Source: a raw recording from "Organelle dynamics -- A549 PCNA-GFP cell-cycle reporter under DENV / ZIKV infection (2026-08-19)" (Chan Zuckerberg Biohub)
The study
A549 human lung adenocarcinoma cells, endogenously tagged with PCNA-GFP (a cell-cycle reporter of S-phase replication foci), were left uninfected or infected with dengue or Zika virus at MOI 5. They were seeded at 70,000 cells per well and imaged live in 3D on the mantis label-free and light-sheet microscope, 25 fields per condition.

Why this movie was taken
It is one field of the uninfected control, well B2, part of a collection comparing organelle and cell-cycle dynamics with and without infection; it was not chosen for any event. Left panel: PCNA-GFP fluorescence (white). Right panel: label-free phase of the same field, one plane. There are 67 frames, 30 min apart, from 5 h to 38 h after the other wells were infected; 0.227 µm per pixel. Fluorescence is a projection that may not span the whole cell depth, reduced in size, shown with gamma 0.55 and fixed contrast; the brightest parts can saturate. Bleaching, drift and focus are uncorrected. Virtual-stain channels are not shown, and no channel reports infection. Fields of one well may overlap, so they are not independent replicates.

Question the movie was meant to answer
How do PCNA signal and cell appearance behave over time in uninfected cells, as a baseline for the infected wells?

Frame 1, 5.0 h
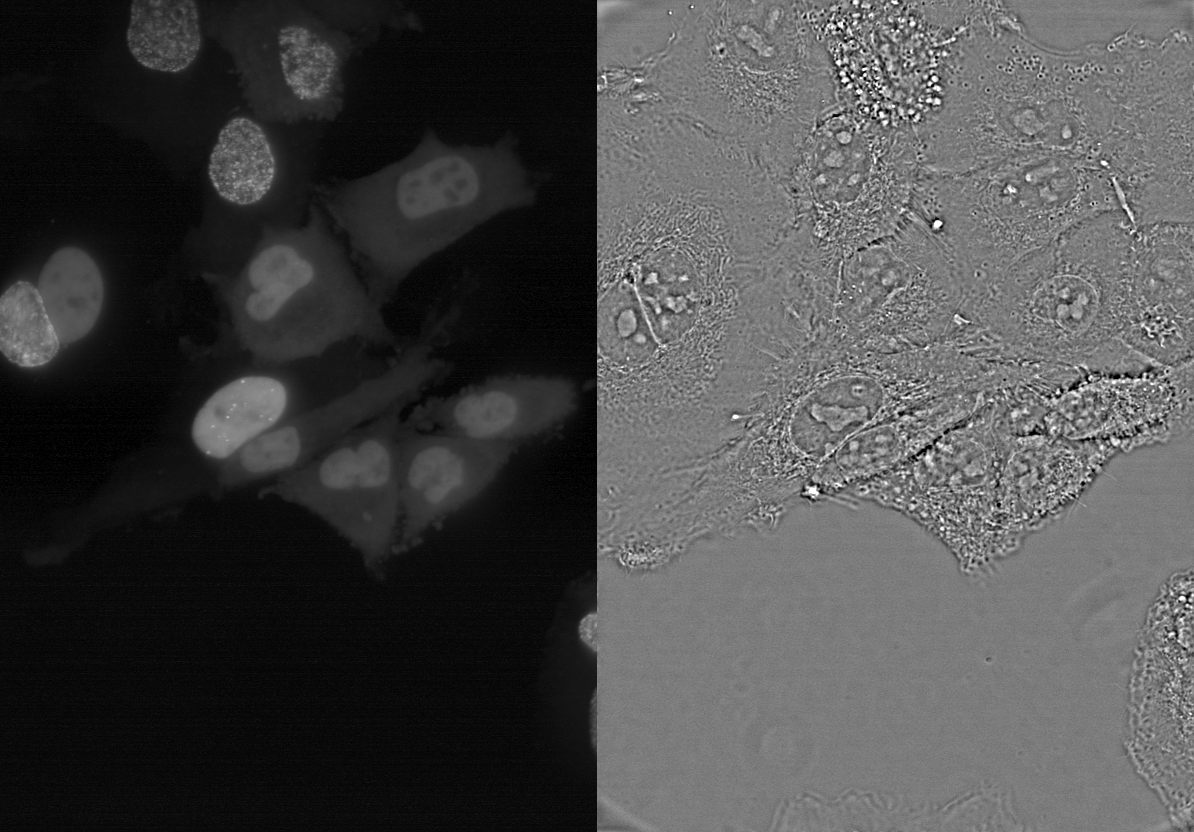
These A549 lung epithelial cells report their own DNA replication. PCNA is the sliding clamp that tethers DNA polymerase to the template. In G1 and G2 it is mostly diffuse in the nucleus, whereas in S phase it is loaded at replication sites and gathers into foci, typically many and fine early, around the nuclear rim and nucleoli in mid S, and few and large late. At mitosis the nuclear envelope breaks down and PCNA spreads through the cell. Without virus, this field should show how ordinary cycling, division and migration look, the baseline against which infected wells can be judged.

The population is asynchronous. Three nuclei toward the top are packed with PCNA foci and are replicating; another at the left edge also outlines its rim, suggesting mid S. The brightest nucleus holds only scattered puncta over a strong diffuse pool, probably late S nearing G2, though a single frame cannot exclude S-phase entry. Several dimmer nuclei, some lobed, lack foci and sit in cells with visible cytoplasmic PCNA, probably G1. Nucleoli exclude PCNA and appear as dense bodies in phase. The cells form a spread sheet with open substrate beside it, leaving room to migrate and divide.

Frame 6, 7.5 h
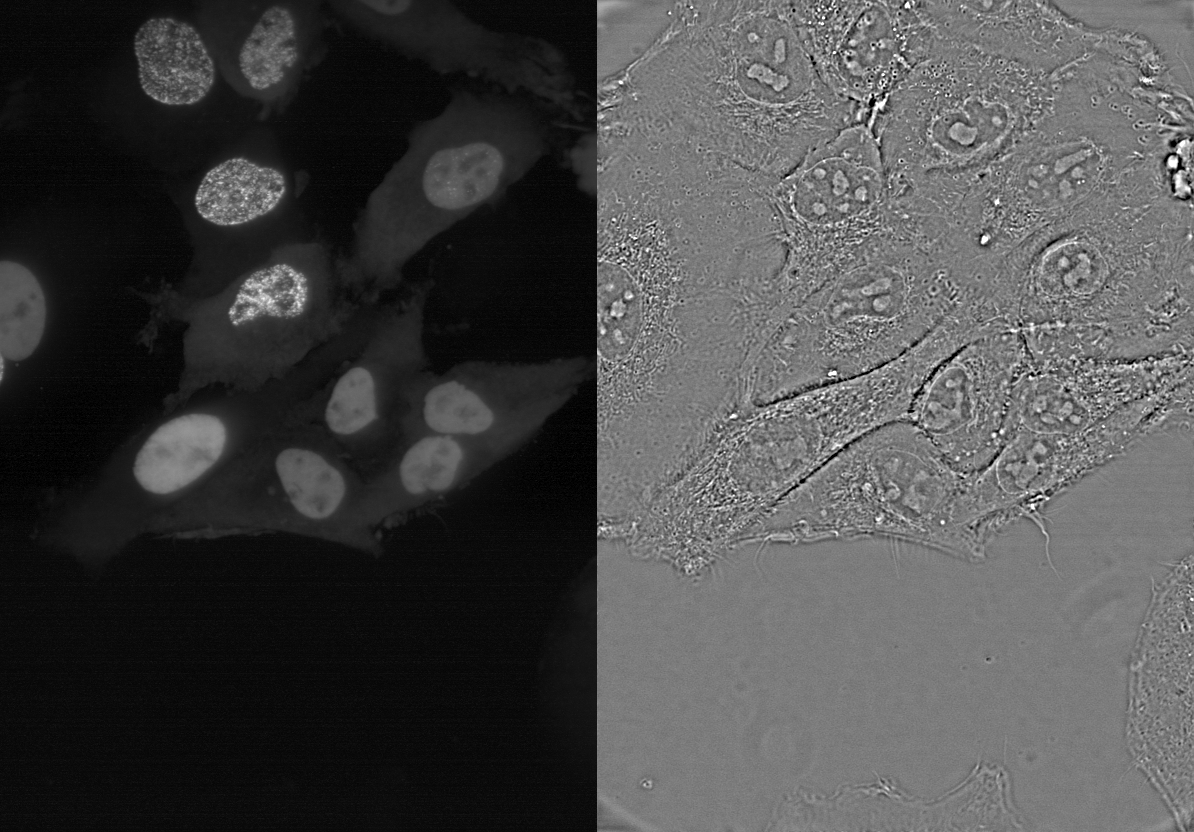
The lobed nucleus in the middle of the sheet has entered S phase, supporting the earlier G1 reading. Its PCNA was largely diffuse until 5.5 h, then filled the nucleus with foci by 6.0 h and stayed focal. Such a fast switch suggests that clamps were loaded from an existing pool as origins fired, rather than newly made. A neighbour with prominent nucleoli turns faintly granular at 7.5 h, perhaps starting the same transition.

The brightest nucleus did the opposite: its last puncta disappeared by about 6.5 h, leaving strong diffuse PCNA. This supports late S passing into G2, as clamps unload when replication ends. The three upper nuclei keep their foci, so their S phase lasts beyond this interval.

At the right margin a partly visible cell rounded by 7.0 h, with even PCNA and long radiating retraction fibres, and was blebbing at 7.5 h; it is probably passing through mitosis.

The compact cells at the free edge spread and flattened, and their diffuse nuclear PCNA rose, probably as G1 advanced, though flattening or focus may contribute. Some nuclei clear in phase show no detectable PCNA-GFP, so their cycle stage cannot be read.

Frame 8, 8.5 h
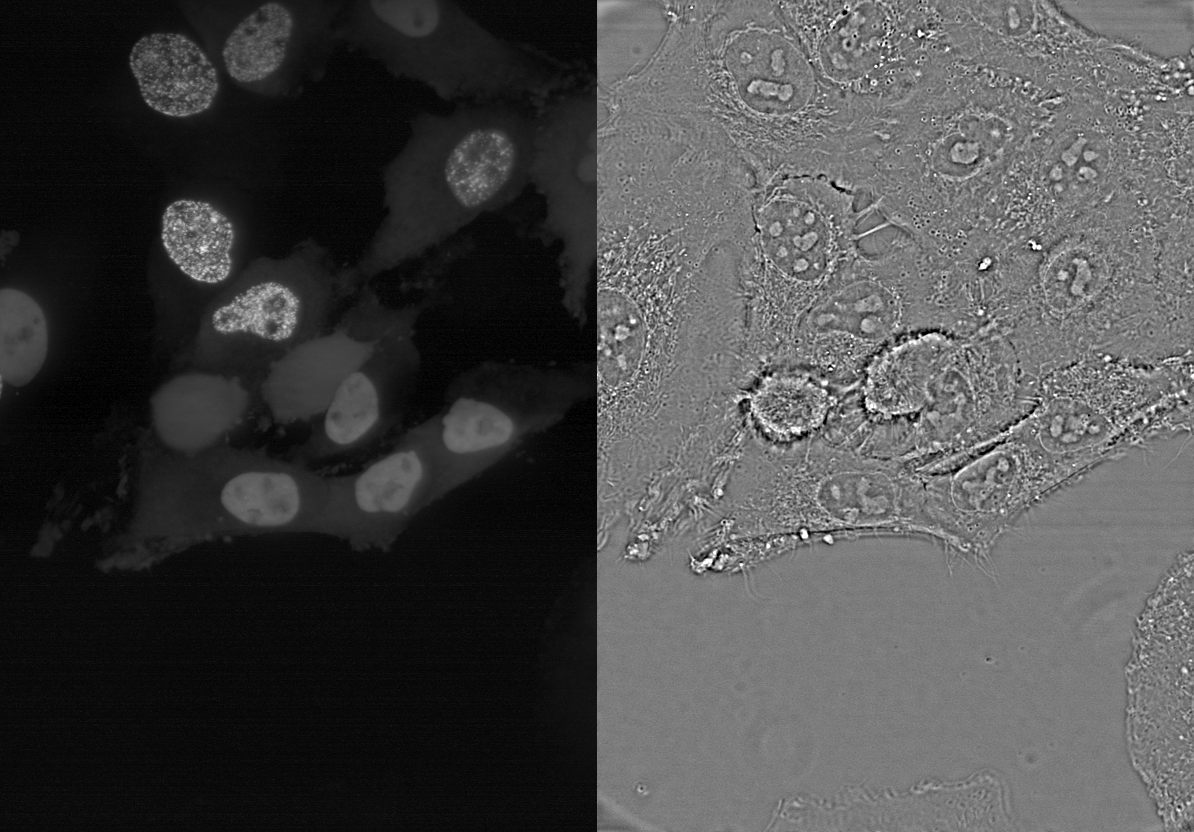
The bright-nucleus cell has divided, confirming its G2 reading. Its nucleus was intact at 7.5 h. By 8.0 h the cell had rounded, with PCNA uniform throughout, so its envelope had broken down. By 8.5 h two separate daughters lay in its place, putting breakdown and cleavage within about an hour. The dimming is probably mostly dilution of the nuclear pool into the whole cell, not destruction of PCNA. Neither daughter shows a PCNA-filled nucleus yet, so nuclear import has probably not caught up. Only about 1.5 h separates the last puncta from rounding, short for G2 in human cells, so those puncta may not all have marked active replication.

Rounding left strands on the substrate, probably retraction fibres, and the adjacent edge cell shifted toward the vacated space.

The granular neighbour did enter S phase: distinct foci filled its nucleus by 8.0 h and persisted. The lobed and upper nuclei keep replicating, while the edge cells' PCNA stays diffuse, consistent with G1.

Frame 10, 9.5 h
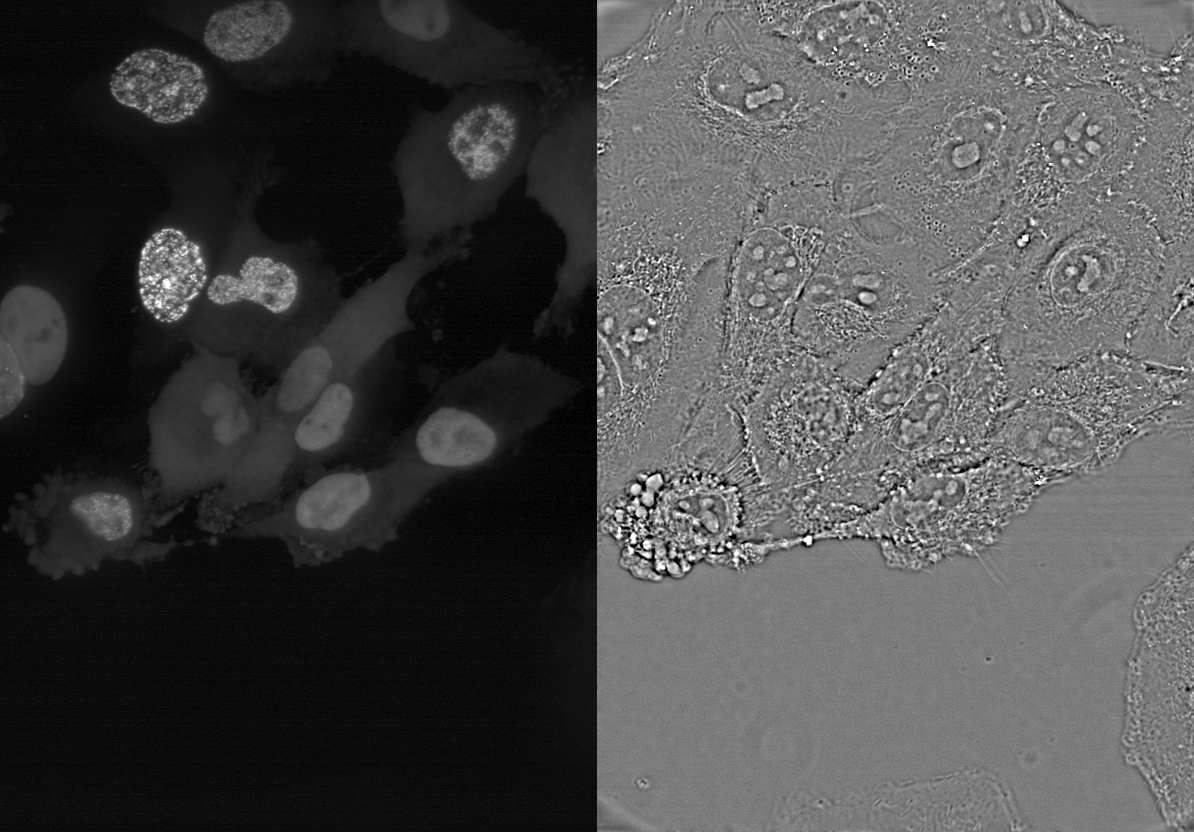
The two daughters are leaving mitosis and rebuilding their nuclei. PCNA was uniform in both at 8.5 h; faint nuclei appeared by 9.0 h and stand out more clearly by 9.5 h, as expected when resealed envelopes resume import. Much PCNA remains cytoplasmic, so recovery is incomplete. Both cells respread, one becoming elongated and the other keeping a lobed nucleus, probably from uneven envelope reassembly.

The leftmost edge cell abruptly contracts. Its nucleus is indented with faint puncta at 9.0 h; by 9.5 h the cell has pulled away, with a smaller, more punctate nucleus and a cluster of surface blebs. Blebbing implies high actomyosin tension detaching membrane from cortex. S-phase entry during a transient contraction is possible, but so is stress or early apoptosis, with puncta from DNA damage or nuclear compaction. Whether it respreads will help decide.

The brightest replicating nucleus now has coarser foci and a stronger rim, suggesting mid S. The lobed nucleus narrows at its neck while both lobes keep replicating.

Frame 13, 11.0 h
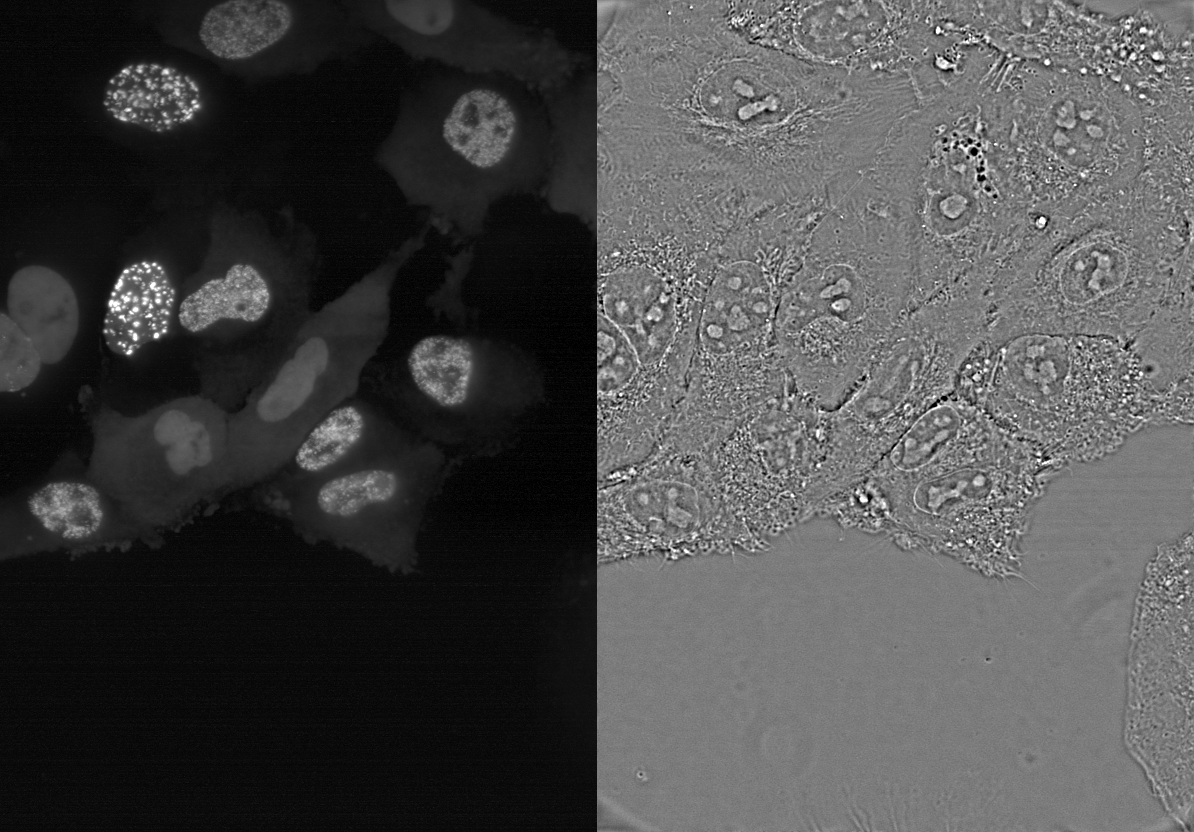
Four cells along the free edge have now entered S phase within about an hour of each other. PCNA in three of their nuclei was diffuse at 9.5 h, granular by 10.0 h and clearly focal by 10.5 h, confirming that they had been in G1. The fourth, the blebbing cell, lost most of its blebs and respread by 10.5 h as its nucleus enlarged and filled with foci. That argues against apoptosis and favours S-phase entry alongside a reversible contraction. Such close timing suggests related cells born together, though shared edge conditions could also contribute.

The brightest replicating nucleus has progressed to fewer, larger foci against a darker nucleoplasm, and one upper nucleus follows. This pattern fits late S, when clustered heterochromatin forks hold much of the PCNA.

The lobed nucleus broadened at its neck as it kept replicating, so the earlier narrowing was reversible deformation. The daughters' nuclei stand out slightly more but remain free of foci, consistent with early G1.

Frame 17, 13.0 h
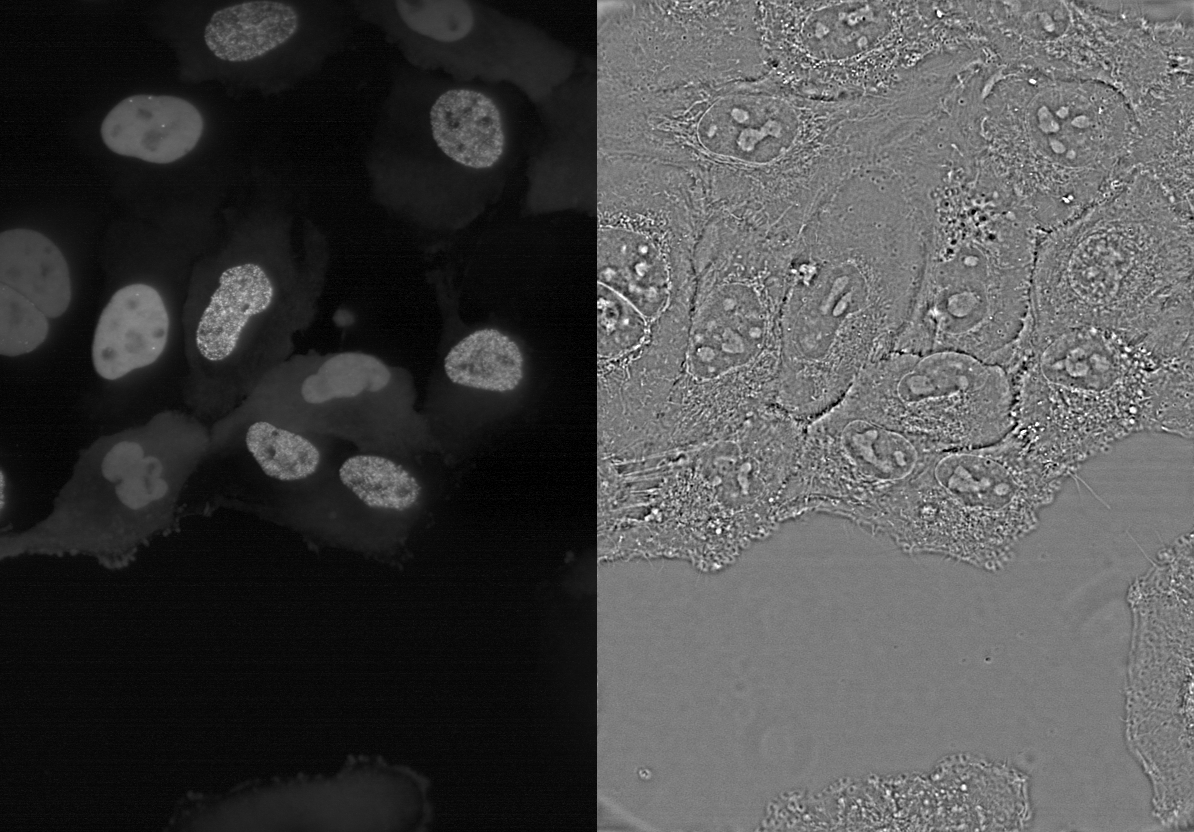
Two cells have finished replicating almost together. The coarse late-S foci that filled both nuclei at 11.0 h were nearly gone by 11.5 h, leaving bright, even PCNA with nucleoli as dark gaps. As the last forks terminate, clamps are probably unloaded back into the nucleoplasmic pool. Both had foci from the start of the movie, so their S phase lasted at least 6 h, and they are now probably in G2. A few puncta persist in each at 13.0 h, perhaps residual clamps or repair sites. The cell that divided by 8.5 h may therefore already have been in G2 at 5.0 h, rather than late S.

The lobed nucleus is still full of fine foci seven hours after S-phase entry, and the edge cells that remain in view are replicating too. The daughters stay free of foci. The elongated one withdrew its long process, leaving strands, and broadened as its nucleus turned. From 12.0 h another cell spreads into the open substrate, presumably by migration.

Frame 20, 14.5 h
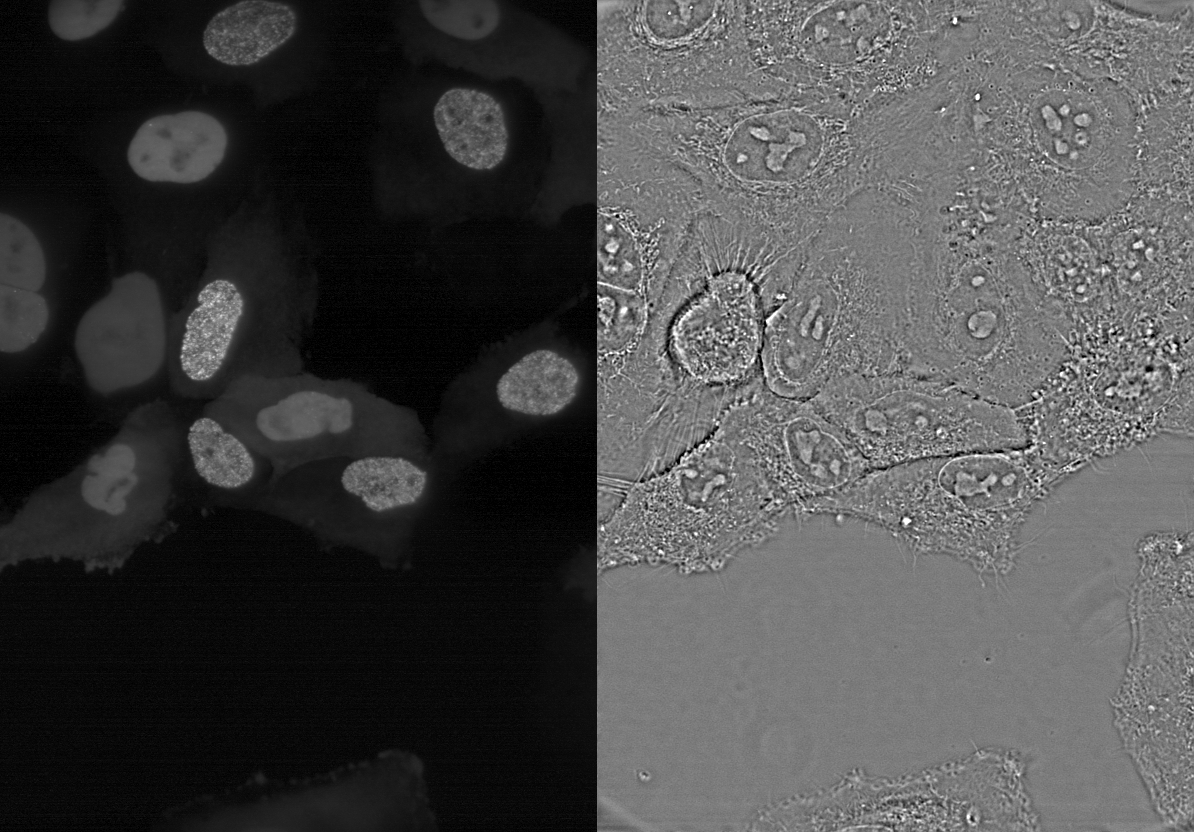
The cell in the middle left of the sheet has entered mitosis, confirming its G2 reading. Its PCNA-filled nucleus and nucleoli were intact at 14.0 h; by 14.5 h the envelope had broken down, PCNA was evenly spread through the cell, and the rounded body hung on radiating retraction fibres. Its replication foci had nearly gone by 11.5 h, so G2 took about 2.5–3 h. The cell that finished replicating alongside it still has an intact, evenly filled nucleus with a few puncta, so G2 length varies between cells.

A cell without detectable PCNA-GFP also divided, at the right. It rounded by 13.5 h and had become two adjacent daughters by 14.0 h; by 14.5 h they were flattening, with nucleoli visible. Cells lacking the signal therefore still cycle; they probably lost or barely express the tagged allele and retain untagged PCNA.

The lobed nucleus and edge cells keep replicating. The earlier daughters' nuclei remain free of foci, consistent with G1.

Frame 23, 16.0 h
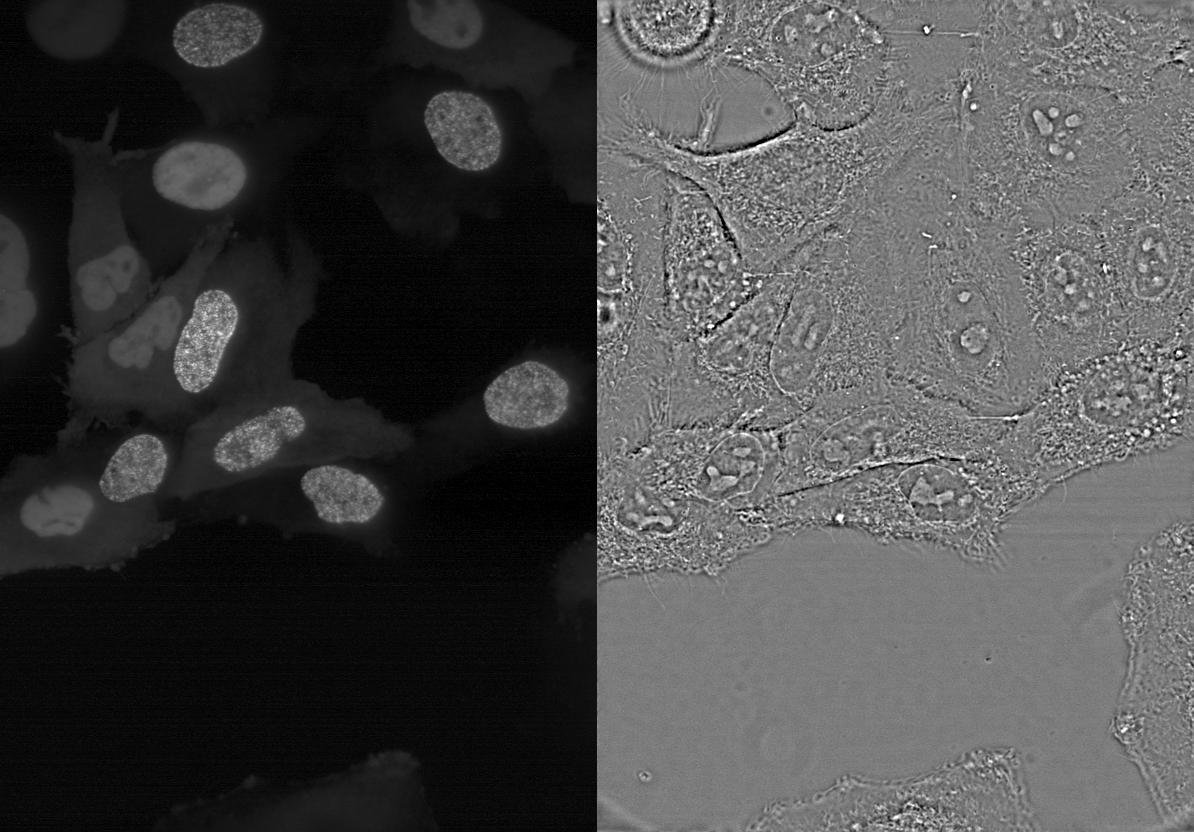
The dividing cell in the middle left has completed mitosis. By 15.0 h it was two separate, heavily blebbing daughters with PCNA spread evenly; by 15.5 h dim nuclei had returned, and by 16.0 h both cells were spreading, with lobed nuclei holding more PCNA. Blebbing at mitotic exit probably reflects cortical contractility that relaxes as adhesions re-form.

A second cell, at the upper left, entered mitosis. Its nucleus was intact at 15.0 h; by 15.5 h the cell was round, with dim, uniform PCNA, and it stays so at 16.0 h. Retraction fibres cross the gap it opened in the sheet.

One of what appear to be the daughters born by 8.5 h has entered S phase: its PCNA was diffuse through 15.5 h and focal by 16.0 h, giving a G1 of about 7.5 h. Its probable sister remains diffuse, so sisters need not start together. The other G2 cell is still intact after more than 4 h; its nucleolar gaps are fading, perhaps from approaching prophase or defocus.

